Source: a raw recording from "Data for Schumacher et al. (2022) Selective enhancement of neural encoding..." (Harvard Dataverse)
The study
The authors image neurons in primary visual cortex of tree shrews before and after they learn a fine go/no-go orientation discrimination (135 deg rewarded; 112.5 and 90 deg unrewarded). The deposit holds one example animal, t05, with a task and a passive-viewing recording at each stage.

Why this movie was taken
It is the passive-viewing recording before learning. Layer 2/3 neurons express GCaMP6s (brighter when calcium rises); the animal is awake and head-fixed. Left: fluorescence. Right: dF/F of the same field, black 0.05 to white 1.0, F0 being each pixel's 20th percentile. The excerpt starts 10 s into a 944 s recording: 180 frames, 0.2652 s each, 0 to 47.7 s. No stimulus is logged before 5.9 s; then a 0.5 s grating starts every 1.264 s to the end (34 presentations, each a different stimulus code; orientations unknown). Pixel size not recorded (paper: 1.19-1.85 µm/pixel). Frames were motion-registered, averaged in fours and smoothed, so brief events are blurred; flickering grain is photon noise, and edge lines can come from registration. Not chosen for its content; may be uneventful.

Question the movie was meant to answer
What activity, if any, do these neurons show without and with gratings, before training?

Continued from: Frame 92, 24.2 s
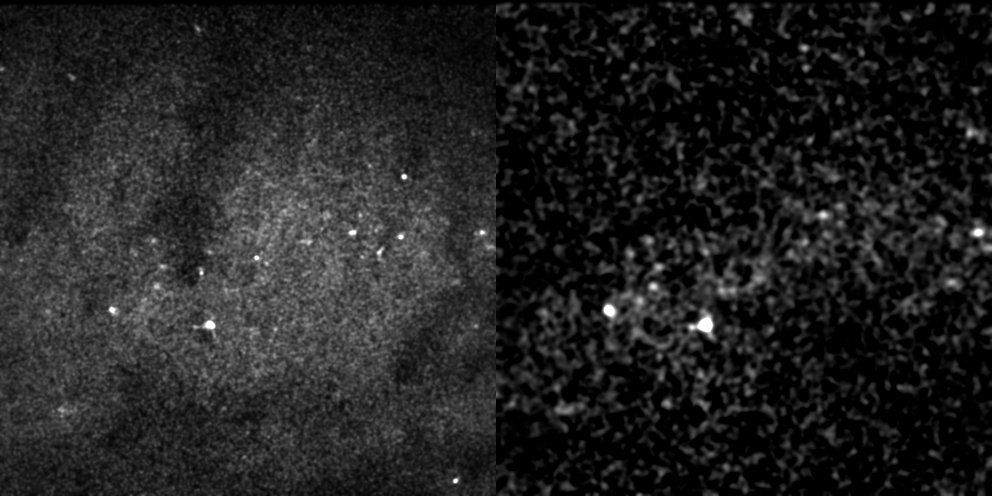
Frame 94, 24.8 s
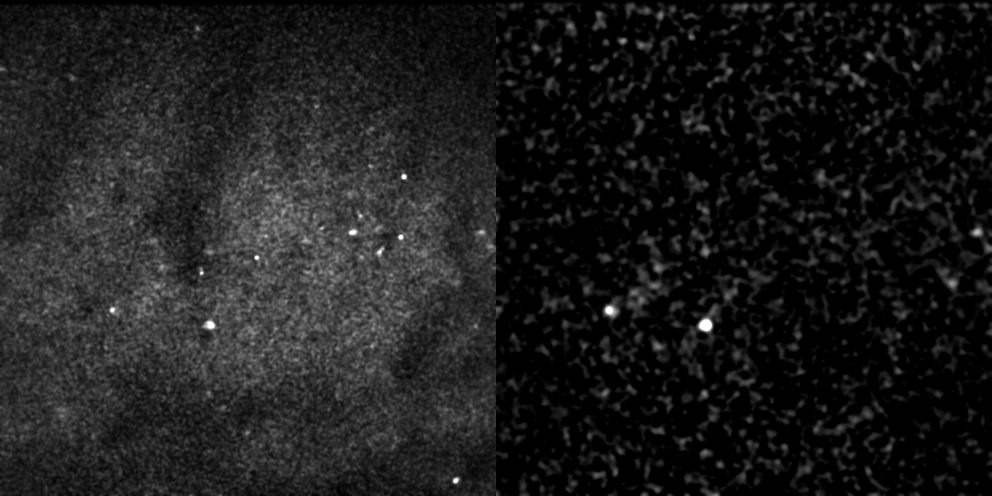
The cortex is in the blank after the fifteenth grating, which ended near 24.1 s, and shared activity drains away while a few strongly driven neurons hold their calcium. The neuropil band between the third neuron and the far flank thins by 24.5 s and is almost gone by 24.8 s, as expected if synaptic drive ended with the stimulus. Small cells or processes within it fade just as quickly, probably because their modest signals soon drop below the display floor.

The third neuron stays intense, but its short extensions weaken by 24.5 s and vanish by 24.8 s, leaving a rounded soma. This fits proximal dendrites, which have more membrane per volume and can clear calcium faster, though their signal may simply have started smaller. The further-out neuron shrinks and dims slightly, which supports slow decay without renewed spiking. The far-flank cell remains bright at 24.5 s and then drops sharply. The sixteenth grating has not yet begun.

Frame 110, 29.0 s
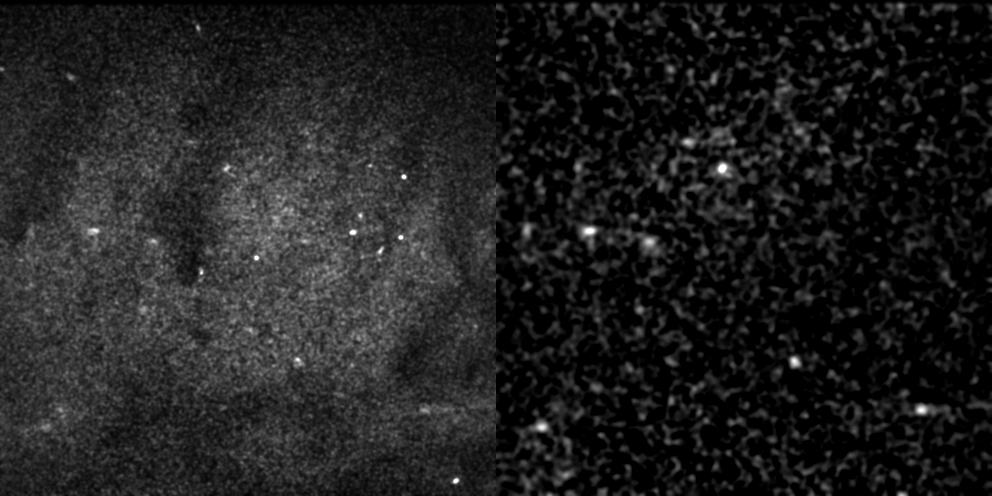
The cortex passes activity through four changing groups of neurons, one after each grating. After the sixteenth (on near 24.9 s), one member of the recurring pair is intense by 25.3 s while its partner fades, and the further-out neuron, its neighbour near the pair and cells at the edge of the field on that side brighten too. This is largely the group that answered the seventh grating, again without the partner, which favours stimulus preference over unreliable firing. The third neuron loses half its signal in about 0.5 s and is nearly gone by 25.9 s, as expected when GCaMP6s releases calcium after firing stops.

By 26.9 s, after the seventeenth grating, one edge neuron has regained its signal and the distant neuron of the sixth and eleventh gratings is bright, with diffuse neuropil signal spreading near the former. The eighteenth instead probably drives the ninth- and twelfth-grating cell: it is bright from 27.7 to 28.5 s, while a weak neighbour and distant flank signals follow.

The nineteenth, on from about 28.7 s, accompanies scattered signals at 29.0 s: a neuron across the shadow, the distant neuron, the neuron further out and, more weakly, the pair member that fired alone to the sixteenth, while the eighteenth-grating cell fades. This turnover favours selective recruitment.

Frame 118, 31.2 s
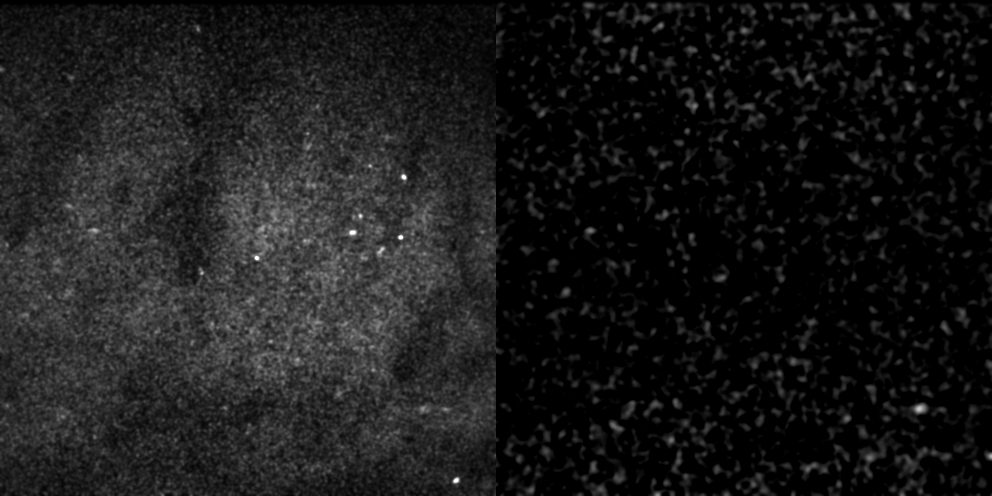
The nineteenth grating's response peaks, then the cortex falls nearly silent. At 29.3 s, just after the grating ended, two neurons across the vessel shadow are bright, and on its other side so are one pair member and the neuron further out; the second pair member stays dark. Two of these were weak at 29.0 s, and diffuse neuropil signal has grown around the group, as expected if GCaMP6s lags a shared synaptic volley. This is another response that splits the pair.

The neuropil and smaller signals weaken first. The two cells across the shadow hold to 29.8 s, and of this group only the neuron further out is still clear at 30.4 s, probably because it carried more calcium or fired longer.

The twentieth grating (about 29.9 to 30.4 s) recruits few cells. The distant neuron, already active, brightens slightly at 30.4 s, and its partner from the sixth and eleventh gratings rises beside it amid faint neuropil signal, so this small response probably belongs to that same distant pair. Both have faded by 31.2 s, the first more slowly. The steady spots persist, so lost focus is unlikely; this stimulus may suit few neurons here. The twenty-first has only just begun.

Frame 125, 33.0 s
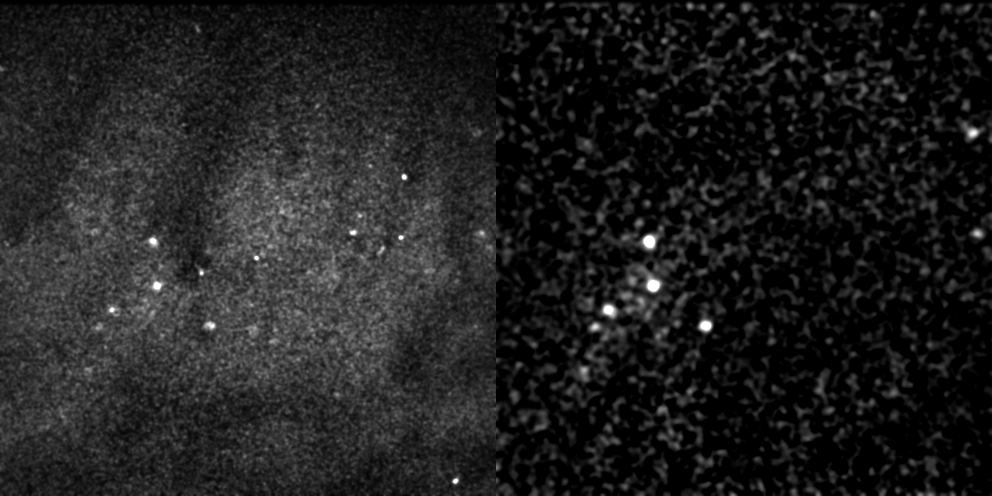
The cortex recovers from near silence and responds to two gratings with different groups of neurons. The twenty-first (about 31.2 to 31.7 s) probably makes the third neuron, near the end of the vessel shadow, fire a burst: it goes from near background to bright by 31.4 s. The cell of the ninth, twelfth and eighteenth gratings and a far-flank cell follow by 31.7 s. Neuropil signal spreads around the strong cell until 32.0 s and is gone by 32.5 s, while its soma stays bright, again consistent with a larger somatic calcium load. This prompt recovery makes a lasting loss of responsiveness after the twentieth unlikely, though a brief dip remains possible.

The twenty-second, on from about 32.45 s, then drives the recurring pair. Both are nearly silent at 32.5 s, bright by 32.8 s and stronger at 33.0 s, joined by a row of cells further out, local neuropil and two different far-flank cells, which also answered earlier gratings that drove the pair. The third neuron shrinks without renewal, so its residual signal is probably GCaMP6s decay. Another joint response after silence favours overlapping tuning in the pair.

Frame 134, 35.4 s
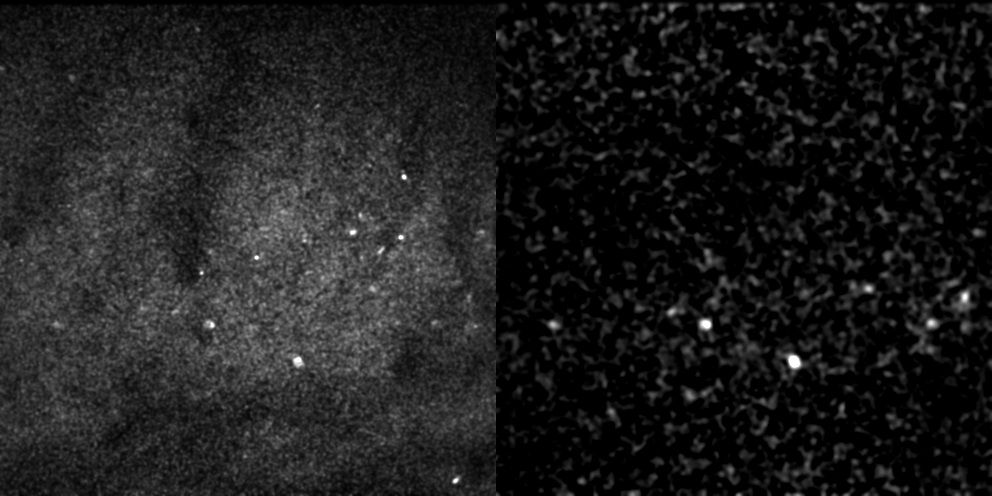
The cortex moves from the pair to the third neuron near the end of the vessel shadow, then to the cell of the ninth, twelfth and eighteenth gratings. After the twenty-second grating ends near 32.95 s, the row further out loses its compact signals by 33.6 to 33.8 s, leaving a patchy band of small processes or neuropil that has nearly gone by 33.8 s. The pair holds calcium longer, but one member reaches background by 34.6 s and the other by about 35 s, neither with clear renewal.

The third neuron, which answered the twenty-first grating, falls to under a third of its peak by 33.6 s, supporting decay. The twenty-third (about 33.7 to 34.2 s) then probably makes it fire anew: it brightens at 33.8 s and is intense from 34.1 to 34.9 s. The frame at 33.8 s already includes the onset, so no earlier spontaneous firing is needed. Two far-flank cells and two cells across the shadow rise more weakly and peak around 34.4 s.

The twenty-fourth, on from about 35.0 s, probably drives the ninth-grating cell again, faint at 35.2 s and intense by 35.4 s, with weaker cells on both flanks. The third neuron shrinks, consistent with slow GCaMP6s decay.

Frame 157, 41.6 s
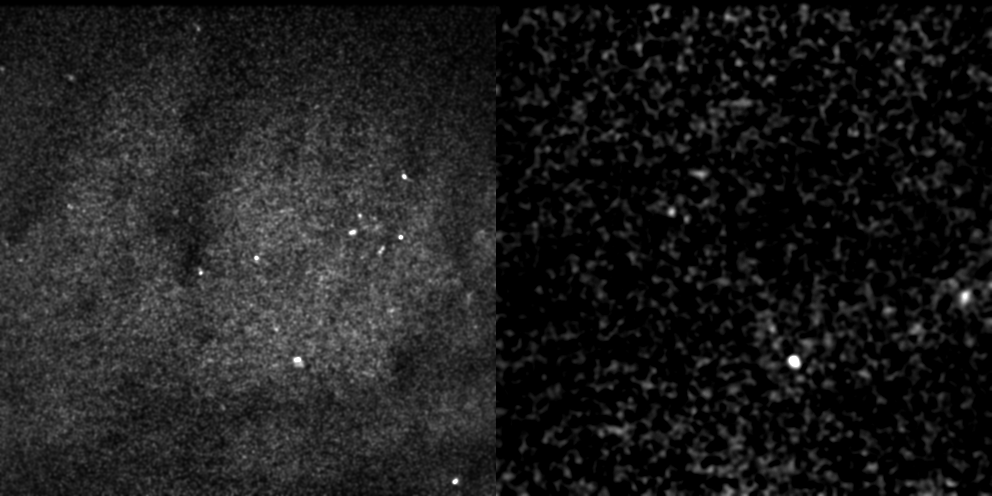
One neuron, the cell of the ninth, twelfth and eighteenth gratings, now stays bright across several stimuli. It is intense from 35.4 s to about 38 s and again from 40.5 s to 41.6 s, too long for GCaMP6s decay after one burst. It fell to about a third of its peak by 40.0 s, when focus had largely recovered from a shift at about 38 to 39.5 s, then rose steeply after the twenty-eighth grating (on near 40.0 s). It therefore probably did not fire without pause: repeated drive by several gratings explains it better than a self-sustained state, though firing between gratings remains possible.

The twenty-fifth grating recruits no other clear cell. The twenty-sixth (on near 37.5 s) drives a cluster around this neuron and out to the flank by 38.1 s amid neuropil signal; these cells begin to rise before the focus shift, so their response is real calcium entry. By 39.4 s most have faded, and the twenty-seventh has lit different cells, some beside the vessel shadow and one of the distant pair. These outlast the loss of focus, so motion alone does not explain them. The twenty-eighth brings neuropil signal and far-flank cells back around the long-active neuron, as the twelfth and eighteenth did.

At 41.6 s, early in the twenty-ninth, a far-flank neuron is brightening again.

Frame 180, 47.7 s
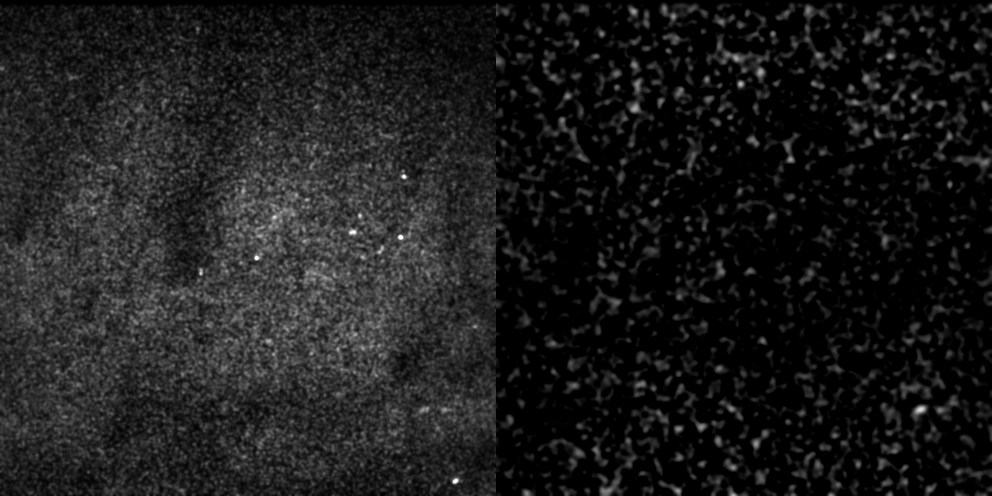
The long-active neuron stops firing, and the last gratings each recruit only a few cells. After a further flank response to the twenty-ninth grating (about 42 s), that neuron stays intense to 43.4 s, then declines smoothly to a trace by 45.0 s, as expected when GCaMP6s releases calcium after spiking ends. It rises again, to under half its earlier level, at 45.6 to 45.8 s, just after the thirty-second grating (on near 45.1 s), so it probably fired a smaller burst. Steady spots hold throughout, so focus does not explain this sequence.

The thirty-first grating (about 43.8 to 44.3 s) recruits two neurons on the pair's side of the vessel shadow, one of them the neuron further out, and the distant neuron of the sixth and eleventh gratings, with faint neuropil signal around the former. The first two are faint or gone by 45.6 s.

The thirty-third grating (on near 46.35 s) makes the distant neuron brighten again, peaking near 47.4 s with a weaker rise in its partner, and a small cell near the head of the shadow brightens after both the thirty-second and thirty-third. The thirty-fourth has only just begun. Overall, before training, little clear activity precedes the gratings, then sparse, changing and recurring groups respond, consistent with selectivity but not proof of tuning.

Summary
Layer 2/3 neurons in tree shrew visual cortex combine layer 4 and recurrent input; when they spike, calcium enters and GCaMP6s reports it with a lag. Before 5.9 s the population was quiet: the only small signals came while the steady spots dimmed together (1 to 2 s), so brain motion probably made them. About 0.2 s after the first grating's logged onset, two neurons beside the vessel shadow lit up (6.1 s). Later gratings recruited small groups that changed but also came back. The pair responded together again at 11.2, 15.2, 17.6, 21.6 and 32.8 s; one member also fired without the other (13.9, 25.6, 29.3 s). Other gratings engaged cells across the shadow (8.8 s), a distant pair (12.5, 19.2 s, weakly 30.4 s) or one cell with far-flank neighbours (16.5, 20.3, 27.7, 35.4, 40.5 s). Local neuropil signal often rose with the cells and faded first, consistent with brief shared input and a larger calcium load in somata; mouse V1 neuropil likewise answers gratings [PMC5519560]. Some gratings recruited almost nobody new (the 25th, about 36 s, and the 30th, about 43 s). By 47.7 s the field was almost quiet.

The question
The movie answers this partly. Without gratings, no neuron shows activity clear of noise and motion (0.0 to 5.9 s), though averaging could hide sparse firing and the baseline is short. With gratings, sparse groups of neurons repeatedly brighten within a few hundred milliseconds of onset: the pair at 11.5 s, a wider group at 17.9 to 18.4 s, and scattered cells at 29.3 s. The number of strongly active cells roughly doubles, from about two around onset to about four 0.5 to 0.75 s later. Their turnover suggests stimulus selectivity before training. It does not establish tuning, because orientations are unknown, every code appears once, and calcium from one response can outlast the 1.264 s cycle.

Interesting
1. The pair responds together to about six stimulus codes, yet one member fires without its partner to the 7th, 16th and 19th gratings (13.9, 25.6, 29.3 s), and the 7th and 16th share several other cells. The codes may share a feature that both cells prefer, with one cell more broadly tuned. I am fairly sure of the pattern, less so of its cause. Repeated, known orientations would separate tuning from noise correlation; paired recordings could test for a connection.

2. One neuron is bright in most frames from 35.4 to 43.7 s. It dropped by 40.0 s and rose again with the 28th grating, so repeated drive is likelier than one sustained state, though a focus shift at 38 to 39.5 s blurs the gap. Confidence is moderate. Brighter-range recordings (its signal saturates), long blanks and targeted electrical recording would help.

3. Whole groups recur although no code repeats: 9, 12, 18, 24 and 28 look alike, as do 1, 5, 10 and 13, and 6, 11, 17 and 20. Across 26 chosen cells, such similarities exceed those found when each cell's responses are shuffled. The codes may fall into families of similar orientation, or local networks may fire as units. Confidence is moderate that the groups are real, low on the cause. The stimulus key would decide between them.

